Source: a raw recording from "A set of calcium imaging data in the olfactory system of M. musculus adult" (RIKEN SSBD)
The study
Two-photon calcium imaging in living adult mice at several stages of the olfactory system, comparing activity during nasal airflow (natural breathing, artificial sniffing or continuous flow) and during odors at several dilutions.

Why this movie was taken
It is one of several strip recordings labelled "on running wheel", scanned fast to follow single sniff cycles. Awake natural breathing is inferred from that label, although the archive title says artificial sniffing. Mitral/tufted cells of the olfactory bulb express GCaMP6f (Thy1 line; brighter when calcium rises); that the signal comes from their dendrites in glomeruli is inferred. Both panels show the same 509 x 24 µm strip, 0.66 µm per pixel. Top: fluorescence in gray, lightly smoothed. Bottom: dF/F, blurred by 5 µm: black no change, red +30%, yellow +80%, white +150% or more, blue -25%, cyan -50%. The reference is the movie mean, not a resting baseline. 424 frames, 0.035 s apart, cover 60.0 to 75.0 s of a 467 s recording. No odor is listed, sniff and running times are unknown, and motion and bleaching are uncorrected, so tissue movement can also change the signal.

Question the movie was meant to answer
Does calcium change along the strip in an awake mouse with no listed odor, and if so where, when and with what timing?

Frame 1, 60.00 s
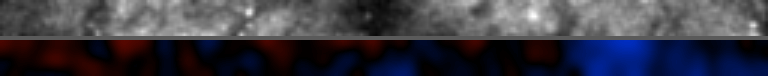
Mitral and tufted cells, the output neurons of the olfactory bulb, each send a primary dendrite into a glomerulus, where axons of sensory neurons carrying one receptor type release glutamate onto them. Periglomerular and short-axon cells restrain this input, and the output cells pass the result to olfactory cortex. Inhaled air brings odorant to the nose and, in other work, airflow alone drives sensory axons in about half of glomeruli and mitral dendrites in more (reviewed in PMC13116878), so breathing could drive glomeruli rhythmically. When the dendrites depolarize, calcium enters and GCaMP6f brightens within tens of milliseconds, then fades, with a half-decay near 140 ms in cortical cells of one Thy1 line (PMC4177405), so rapid sniffs can partly blur together. The recording asks whether such activity appears without a listed odor, and whether neighbouring glomeruli share its timing.

The strip crosses patches of labelled neuropil, probably several glomeruli, split by a dim gap that may be a vessel or a space between glomeruli. The dendrites seem to be in a quiet moment: most lie near their movie-mean calcium, with small patchy deviations. One stretch about 57 µm wide, well beyond the gap, sits about 10-15% below its mean, and the neuropil past it is more weakly reduced. That territory may be between periods of activity, since the mean includes its active periods, but tissue displacement could also lower it.

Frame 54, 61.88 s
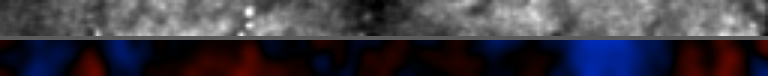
The mitral and tufted dendrites pass through a train of small calcium-like pulses rather than one brief round. Signal in most territories rises and falls together by roughly 5-15 percentage points about every 0.18 s, between five and six times a second, a rate well inside the 2-12 Hz range of sniffing in awake rodents (PMC7378796). Each inhalation could release a little glutamate in many glomeruli at once, and a sensor this fast would show it as partly merged ripples. The leading patch changes from pulse to pulse: neuropil beyond the dim gap at 60.18 s, the first 60 µm at 60.32 s, and patches on both sides of the gap at 60.64 s, where two dendritic patches reach about 15% above the mean.

A shared trough reaches about 10-17% below the mean at 61.49 s while the compact puncta before the gap stay bright and in place, so a passing loss of focus explains it poorly. The territory that began low follows the pulses but stays mostly 5-15% below its mean. From about 61.6 s the far-end neuropil rises alone, reaching 15-20% at 61.67-61.81 s, as a separately driven glomerulus would, although tissue tilt could contribute. A running stride or another body rhythm could also pace the ripple.

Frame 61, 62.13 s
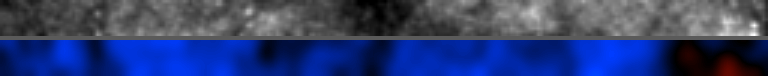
Most of the mitral and tufted dendrites dropped together to roughly 10-20% below their movie mean, either because calcium fell after another weak pulse or because the tissue moved. A slight, shared rise at 61.91-61.95 s faded by 61.99 s, and the signal then fell on both sides of the dim gap over about 0.14 s. GCaMP6f can fade about this fast once glutamate input stops, as might follow an inhalation.

The compact bright puncta before the gap dim strongly at 62.13 s without moving sideways, which suggests a brief shift in depth. That does not show that movement made the dip: a trough nearly as deep passed at 61.49 s with the puncta bright, and the puncta also flicker at moments when the neuropil holds steady. Calcium and movement therefore remain mixed here.

The far-end neuropil was already falling from its earlier solo rise, from about 10% above its mean at 62.02 s to its mean at 62.13 s, so it joined the shared fall from a higher level. The persistently low territory rose slightly and sank with the others, to about 20% below its mean.

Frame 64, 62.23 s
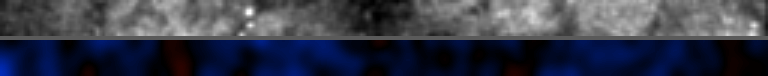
The mitral and tufted dendrites recovered from the dip in about 0.1 s, probably through renewed calcium entry, a return of the tissue to its earlier depth, or both. Nearly the whole strip climbed from roughly 10-20% below its mean to within 10% of it, and neuropil before the puncta gained about 15 points between 62.16 and 62.23 s. The next peak of the small shared ripple would be expected at this moment, and GCaMP6f can brighten this quickly, so a fresh inhalation fits. The puncta returned at the same sites as the neuropil brightened, so refocusing fits as well.

The far-end neuropil kept falling slowly, from near its mean to about 5% below, while its neighbours recovered. It had also fallen with them into the dip, so it did not simply move opposite to them; its earlier solo activity was probably still fading. The persistently low territory lagged its neighbours by about one frame, too little to separate a different input from uneven movement.

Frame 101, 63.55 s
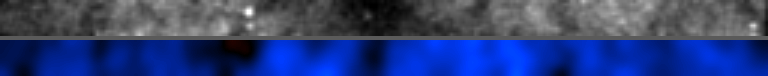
The mitral and tufted dendrites went through a clear excitation that began beyond the dim gap, spread along the strip, and gave way to their lowest calcium so far. Neuropil beyond the gap reached about 15% above its mean at 62.62 s and 25-30% at 62.80 s, when neuropil before the gap was only about 7-13% up. The whole strip then joined at 62.98 s, at roughly 15-20% in most territories. The peaks lie about 0.18 s apart, as successive inhalations adding to a decaying GCaMP6f signal could produce. The lead of the far side looks real: at 62.52-62.55 s the stretch between puncta and gap was still 17% below its mean and neuropil beyond the gap near its mean, with the puncta bright. The previously low territory also joined, reaching about 12%, so its low signal was not fixed.

The signal fell back to the mean within 0.14 s after 62.98 s. The low territory then flashed alone to about 12% at 63.19 s, as one separately driven glomerulus might. The others sank in steps to about 10-20% below their mean by 63.55 s, deepest on both sides of the gap, with the puncta bright. Weaker glutamate release between inhalations could allow this decline. Because the mean includes active periods, this may lie closer to rest than to inhibition.

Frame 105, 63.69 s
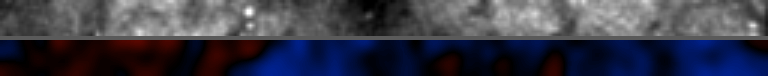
The mitral and tufted dendrites probably entered a new pulse of shared calcium entry, recovering from the low state faster than they had sunk into it. Signal stayed low at 63.58 s and then climbed over about 0.1 s, through 63.62 and 63.65 s, to its level at 63.69 s. Synchronized glutamate release at the start of an inhalation could do this, since GCaMP6f rises faster than it fades.

The neuropil before the puncta reached slightly above its mean, but it also started higher. Beyond the gap, dendrites gained slightly more, about 20 percentage points, yet stayed just below their mean. The stretch between the puncta and the gap gained only about 10 points, possibly through weaker input.

The puncta kept their place and were no brighter at 63.65-63.69 s than at the start, so simple refocusing explains this rise poorly. Uneven movement could still contribute.

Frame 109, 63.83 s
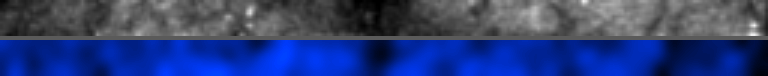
The mitral and tufted dendrites lost their brief gain and sank into another shared low state, probably because calcium fell after a single weak pulse. The decline advanced frame by frame. Neuropil before the puncta went from about 3% above its mean to roughly 18% below in 0.14 s, and most neuropil beyond the gap reached a similar low. This trough follows the last one by a little over a quarter of a second, as one slow breath or two closely spaced weak ones might allow. GCaMP6f can fade about this fast when glutamate release stops. The puncta support real calcium loss: they dimmed at 63.72 s but were bright again at 63.79 s, while the neuropil kept falling.

The far end barely changed, staying about 10% below its mean, so its input may differ or tilt may have masked its fall. The neuropil before the puncta ended slightly below its level preceding the pulse. Small shifts in depth, suggested by the puncta's flicker, may have contributed.

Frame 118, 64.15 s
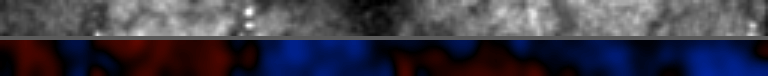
The mitral and tufted dendrites left the shared low state territory by territory, with uneven tissue movement probably mixed with calcium entry. The first 60 µm or so of neuropil led, going from about 15-20% below its mean to roughly 20-25% above by 63.97 s. It held there at 64.04 s, then fell back near its mean. This rise stopped sharply at a dim seam, as expected if one glomerulus received its own input. The neighbour up to the puncta only regained its mean and dipped again while the first stretch stayed high, so the two were not simply rising and falling together.

Movement remains a strong alternative: the far end rose weakly at the same time, and one of the paired puncta faded at 63.97-64.04 s while the other stayed bright.

By 64.15 s, neuropil before the puncta and just beyond the gap had jumped slightly above its mean within one frame. That is abrupt even for GCaMP6f, and the faded punctum brightened with it while the far end sank, so refocusing or tilt probably contributed.

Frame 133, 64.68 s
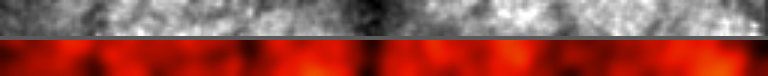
The mitral and tufted dendrites entered their strongest sustained shared excitation so far, and most of it is probably real calcium entry. They first sank into another low state, mostly 5-15% below their mean through 64.43 s. Between 64.47 and 64.50 s nearly all neuropil jumped to about 8-15% above its mean while the puncta were bright and in place. The signal then climbed by steps, with peaks about 0.14 s apart at 64.54 and 64.68 s, to roughly 20-30%. Glutamate pulses arriving faster than GCaMP6f fades would add up this way, so a burst of quick sniffs could supply the drive.

The territories differed in timing. At 64.61 s one patch beyond the gap led its neighbour, as expected of separate glomeruli. The stretch between puncta and gap, which gained little at 63.65 s, became one of the strongest.

The far end surged last, to about a third above its mean, as the puncta dimmed, so tilt may exaggerate its lag. The other neuropil kept brightening, however, so refocusing alone explains this poorly.

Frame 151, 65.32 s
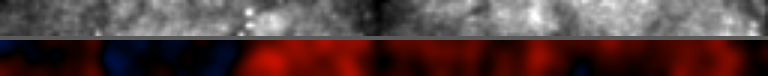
The mitral and tufted dendrites held their shared excitation for about half a second and then left it territory by territory, as expected if neighbouring glomeruli receive separate inputs. Through 65.11 s most neuropil stayed roughly 10-35% above its mean, highest near 64.95 s. Small peaks about 0.14 s apart, near seven per second, rode on the raised level, so glutamate release was probably repeated and summed in GCaMP6f. In other awake mice, sniff bursts raise output-cell signal even in clean air (PMC3610170).

By 65.32 s the neuropil before the puncta had dropped to its mean, and most dendrites beyond the dim gap were near 5-10% above. The stretch between puncta and gap remained about 17% above, with a sharp step at the puncta. Both puncta were bright and in place, so loss of focus explains this split poorly; stronger or later input to that stretch, or weaker local inhibition, could.

The neuropil before the puncta also rose to about 25% at 65.11 s, then lost about 17 points in 0.07 s. That fall is fast for calcium decay alone, so movement may have contributed.

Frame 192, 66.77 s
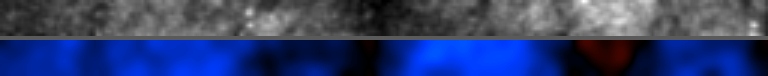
The mitral and tufted dendrites of two territories kept receiving excitation while the shared bout ended around them. One, about 57 µm wide and well beyond the dim gap, fired a train of calcium pulses, peaking near 65.64, 65.82, 65.93, 66.10, 66.25 and 66.60 s, at up to about 25-30% above its mean. Most pulses lie 0.15-0.18 s apart, about six per second, so repeated sniffs could drive them. Sharp edges against the weaker far-end neuropil suggest a single glomerulus with stronger input. This is the territory that began low, which supports its having been between active periods. The stretch between puncta and gap also stayed about 5-18% above its mean until 66.7 s, with smaller pulses in step.

The rest of the strip kept nearly the same beat around its mean, so the territories seem to share timing but differ in strength.

From 66.63 s the signal declined steadily for over 0.1 s. By 66.77 s most dendrites had sunk about 15-23% below their mean, deepest just beyond the gap, while the strong territory stayed slightly above. The puncta dimmed only slightly, so lost calcium explains most of this fall, as when sniffing pauses.

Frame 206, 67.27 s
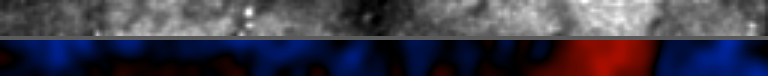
The mitral and tufted dendrites sat in a shared low state for about 0.3 s, then probably began a new round of calcium entry. From 66.81 to 67.06 s most neuropil was about 15-28% below its mean with the paired puncta mostly bright and in place, so lost calcium rather than lost focus best explains it. A pause between inhalations could leave glomeruli with this little input.

The strongly driven territory also dipped, to about 13% below its mean, then led the recovery. It regained its mean by 67.09 s while neuropil just beyond the gap was still about 20% below, slipped back with the others at 67.23 s, and reached roughly 16% above by 67.27 s as most of the strip returned near its mean. Its sharp border with the far-end neuropil again fits one glomerulus with stronger input, now excited repeatedly.

The far end instead rose weakly to about 7% above its mean at 66.99-67.06 s and sank as the others recovered. Its rise began while the puncta were bright, so differently timed input is possible, though tilt cannot be excluded.

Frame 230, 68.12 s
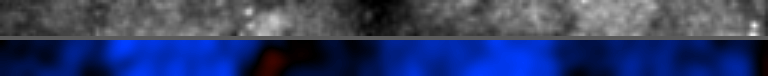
The mitral and tufted dendrites went through a shared excitation of about 0.6 s, with territories joining and leaving at different times. By 67.41 s most neuropil on both sides of the dim gap was roughly 11-15% above its mean, and by 67.48 s 15-26%, while the puncta stayed bright, so glutamate-driven calcium entry is likely, perhaps from a group of inhalations. The strongly driven territory led, jumping to about 28% at 67.30 s and peaking near 32% at 67.45 s. It did not simply fade: it dipped to about 11% at 67.66 s and pulsed again to 21-24% at 67.73 and 67.91 s. The far end joined last, clearly by 67.73 s, and was still above its mean at 67.98-68.01 s after the puncta rebrightened, so tilt alone explains its lag poorly.

After 67.98 s most dendrites lost about 20 points within 0.14 s. Most of this fall came while the puncta were bright, so input probably ceased. The stretch between puncta and gap held about 6% above its mean at 68.05-68.09 s, when neuropil on both sides was already 5-15% below, and reached its mean only at 68.12 s. Separate input or slower local inhibition could explain that delay.

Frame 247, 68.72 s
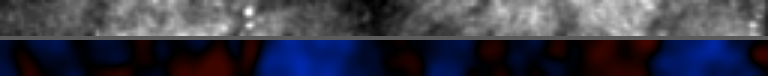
The mitral and tufted dendrites stayed in a shared low state for about 0.3 s, then probably began a weak, uneven recovery. Neuropil just beyond the dim gap was deepest, roughly 20-27% below its mean through 68.44 s. The puncta were bright and in place for parts of this period, as at 68.23 s, so sustained loss of focus explains it poorly; reduced glutamate input, as in a pause between inhalations, fits better. The stretch beside the puncta that had stayed raised sank gradually, to about 10-15% below its mean by 68.23 s, so its delay looks like slower calcium decline.

Most dendrites came within about 10% of their mean at 68.51 s, sank again to 15-20% below by 68.62-68.65 s, then rose near it within 0.07 s, by 68.72 s. Neuropil before the puncta and the strongly driven territory reached their mean, while the stretch between puncta and gap stayed about 12% below, perhaps because its input was weaker or later. However, the puncta dimmed and rebrightened with the last two steps, and the far end sank slightly as the others rose. Refocusing or tilt probably contributed, and a new inhalation-driven round remains unproven.

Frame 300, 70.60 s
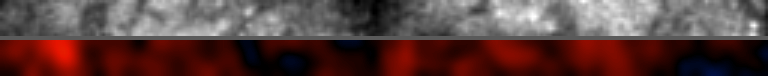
The mitral and tufted dendrites passed through weak, territory-by-territory pulses into a new shared excitation, probably with real calcium entry. The pulses came about every 0.2 s, slower than during the strong bouts, as relaxed sniffing might produce. Neuropil before the puncta and beyond the dim gap rose together to about 10% at 68.90 s. Neuropil just beyond the gap then led, about 15% above its mean at 69.29-69.33 s while neuropil before the puncta was 5-6% below. The puncta were bright at 69.33 s, so tilt explains this split less well than separate glomerular input. A shared trough of about 5-18% below the mean followed at 69.79-69.82 s.

The first 60 µm or so pulsed ahead of its neighbours, to about 6% at 69.93 s and 10% at 70.21-70.25 s, returning to its mean in between, while dendrites beyond the gap stayed at or below theirs. This supports a separately driven glomerulus.

By 70.60 s it reached about 17%, stopping at its dim seam, and most of the strip joined at 10-12%. An inhalation could drive this. The puncta dimmed as the neuropil brightened, so shared loss of focus fits poorly, but movement may have shaped the weak patches beside them and at the far end.

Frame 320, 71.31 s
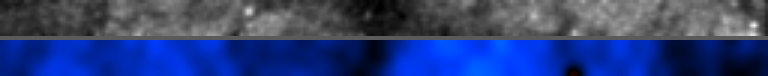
The mitral and tufted dendrites held their shared excitation for about half a second, then dropped into a deep low state. Neuropil beyond the dim gap strengthened to roughly 20-24% above its mean by 70.71 s, and neuropil before the puncta reached 20% by 70.85 s. Most of the strip was still about 10-18% up at 71.06 s. Peaks near 70.57, 70.72, 70.89 and 71.06 s, about six per second, show that the drive was repeated, as successive sniffs would be, and the sag at 70.96 s lay between two of them.

Most dendrites then lost 30-43 points in 0.25 s, ending about 17-25% below their mean, deepest just beyond the gap. The puncta stayed bright at 71.21 s as the neuropil fell, so lost calcium probably accounts for much of this, as when input pauses between inhalations. They dimmed by 71.31 s, so movement may have deepened the end.

Neuropil just beyond the gap led this bout, and the strongly driven territory followed to become the strongest, about 26% at 70.89 s. The far end never joined and finished nearest its mean; different input or tilt remains possible.

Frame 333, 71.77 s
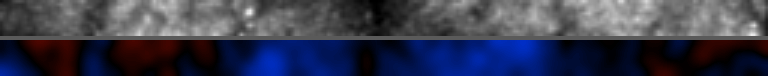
The mitral and tufted dendrites sank further into the shared low state for another 0.3 s, then probably began a new round of calcium entry, led by the neuropil on the near side of the puncta. Most dendrites lay about 15-32% below their mean through 71.63 s, deepest just beyond the dim gap, while the far end stayed within about 12% of its own. Both puncta were bright in place at 71.42 and 71.56 s, so lasting loss of focus is unlikely. Weak glutamate input, perhaps between inhalations, fits better.

Between 71.63 and 71.70 s the neuropil before the puncta gained almost 30 points and reached slightly above its mean, and the first 60 µm rose with it to near its mean. The puncta were no brighter than at 71.56 s, when this neuropil was still low, which favours real calcium entry over simple refocusing. The strongly driven territory recovered almost to its mean by 71.77 s, while dendrites from the puncta to well beyond the gap stayed roughly 10-15% below, as at 68.72 s. Their input may be weaker or later. The rise took two frames, however, so uneven movement may contribute.

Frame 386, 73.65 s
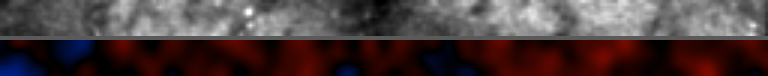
The mitral and tufted dendrites went through another shared excitation, sank weakly and unevenly, and then recovered in two groups. From 72.02 to 72.38 s most neuropil pulsed to roughly 10-23% above its mean, with peaks about 0.18 s apart, as repeated inhalations could drive. The far end was among the strongest, about 24% at 72.16 s, so it can join a bout it skipped earlier, whereas the strongly driven territory barely rose. The puncta were of middling brightness and flickering, so movement may have shaped the relative sizes. By 72.41 s the far end had weakened while neuropil before the puncta and just beyond the dim gap stayed near 13%.

Only neuropil beyond the gap sank much, to about 15-19% below its mean at 72.66 s. The first 60 µm then pulsed ahead, to about 13% at 72.77 s and 18% at 73.12 s. At 73.26-73.44 s neuropil up to a seam well beyond the gap pulsed to about 10-15%, while the strongly driven territory stayed near its mean and the far end about 10% below until 73.33 s. Both joined at 73.58-73.62 s, reaching 10-15%. Later or weaker input to these two territories could explain this, although tilt could too.

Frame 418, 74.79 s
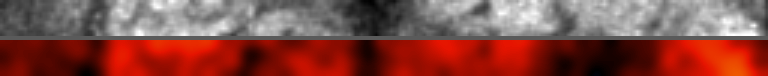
The mitral and tufted dendrites just before the puncta pulsed ahead of their neighbours, and most of the strip joined later, probably with real calcium entry. Most dendrites had first dipped about 10-17% below their mean at 73.90 s and again at 74.08-74.11 s. This neuropil then rose to roughly 12-14% above by 74.18-74.22 s, bounded by the puncta, while the stretch up to the gap stayed about 10% below. It did not hold that level: it returned to or below its mean by 74.33 s and pulsed again at 74.40 and 74.57-74.61 s, about 0.2 s apart, as inhalations could pace. Both puncta were bright at 74.18 and 74.40 s, so loss of focus explains this split poorly; earlier or stronger glomerular input fits better.

At 74.72 s most of the strip jumped within one frame, and by 74.79 s neuropil on both sides of the gap was about 20-25% above its mean, as a strong inhalation could produce, with the far end above 30%. The once strongly driven territory stayed near its mean, so its share varies between bouts. The puncta dimmed sharply at the jump, so movement, including tilt, may exaggerate it and the far end's surge.

Activity without a listed odor is therefore likely here, with both shared and territory-specific timing, but its link to sniffing remains unproven.

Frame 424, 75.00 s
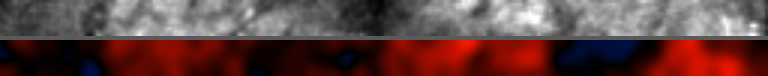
The mitral and tufted dendrites are leaving the shared excitation territory by territory as the movie ends. The stretch between puncta and gap fell first, from about 19% above its mean at 74.79 s to about 10% by 74.86 s and 3% at the end. Neuropil before the puncta held at roughly 25% until 74.93 s and faded to about 12% by 75.00 s, while dendrites just beyond the gap stayed about 17-20% up. These two kept their signal through 74.93 s as the puncta brightened from a dim start, so calcium fits better than refocusing.

The once strongly driven territory slipped back to its mean between raised neighbours. Weaker input, or perhaps inhibition from neighbouring glomeruli, could do this, though tilt could contribute. The far end weakened as the puncta brightened and rebounded as they faded, so its surge at 74.79 s was probably partly movement.

Overall, shared pulses, at about five to seven per second during active stretches, and slower rounds that raise their level are likely without a listed odor, with territory-specific strength and timing. Without sniff or running times, breathing remains a plausible but untested driver.

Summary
Mitral and tufted cells collect glutamate from sensory axons in glomeruli, under the control of local inhibitory cells. GCaMP6f reports the resulting calcium entry, probably in their dendrites. Two time scales appear. Small pulses, typically about 7 percentage points, recur every 0.14-0.28 s (median 0.18 s), nearly in step along the strip. Slower swings raise and lower their level.

Shared excitations, roughly 10-35% above the movie mean, came at about 62.77-63.01, 64.54-65.32, 67.38-67.94, 70.64-71.06, 72.02-72.38 and 74.72-75.00 s, the strongest near 64.95 s. Low states, mostly 10-30% below the mean, came at 63.51-63.87, 66.77-67.06, 68.12-68.48 and 71.28-71.70 s, probably as input weakened. Territories often joined or left separately: one about 57 µm wide pulsed to 25-30% at 65.82-66.60 s and led again at 67.09-67.30 s, yet was back at its mean by 75.00 s. Repeated inhalation could drive both scales. The dip and rebound at 62.13-62.23 s may be mixed with movement, since compact puncta dimmed and returned with them.

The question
The movie answers much of it. Calcium very likely changes along most of the strip, on both sides of the dim gap, without a listed odor. The slow lows are not losses of focus at the puncta, which were as bright then as in the movie as a whole. Sideways movement was small (about 0.2-0.3 µm) and explained little of the shared signal. Movement in depth is not excluded: puncta brightness varied with the slow swings, mostly in the opposite direction, though near the display ceiling, and a faint sideways tremor shared the fast beat. Timing is largely shared: a single common pattern carries about three quarters of the variance, and the fast pulses have no lag resolvable at 35 ms. Territory-specific timing shows at 62.52-62.80, 65.32, 68.05-68.09 and 74.22 s. The fast rhythm of about 5-6 per second fits awake sniffing (2-12 Hz, PMC7378796), and in other awake mice sniff bursts raise output-cell signal even in clean air (PMC3610170). Two sibling recordings on the wheel show a similar fast rhythm. Without sniff or running times, breathing remains untested; strides or stray odor are not excluded, and far-end timing is the least secure.

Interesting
1. One territory changed its relative response: strongest at 65.82-66.60 and 67.30-67.91 s, among the strongest at 70.89 s, weak at 72.02-72.38 and 74.79 s. Its sensory drive or local inhibition may vary with sniffing or running. Fairly sure of the change, unsure of the cause; record sniffing, speed and a red structural marker together, then block inhibition locally.

2. The leading territory changed: neuropil beyond the gap at 62.62-62.80 s, the strongly driven one at 67.09-67.30 s, the first 60 µm at 70.21 s, and neuropil before the puncta at 74.22 s. Glomeruli may prefer different airflow or sniff strengths. Moderately sure, since the puncta were bright for several of these; align many depth-corrected cycles to inhalation and compare lags, with glomerular borders mapped.

3. Pulses came faster when the shared level was high (about 0.165 s apart) than when it was low (about 0.24 s), so fast sniffs may sum in GCaMP6f. The two sibling recordings did not show this link, so it may be chance or a slower brain state. Low to moderate confidence; compare naris closure and controlled airflow at set rates, and image glutamate with a faster sensor.

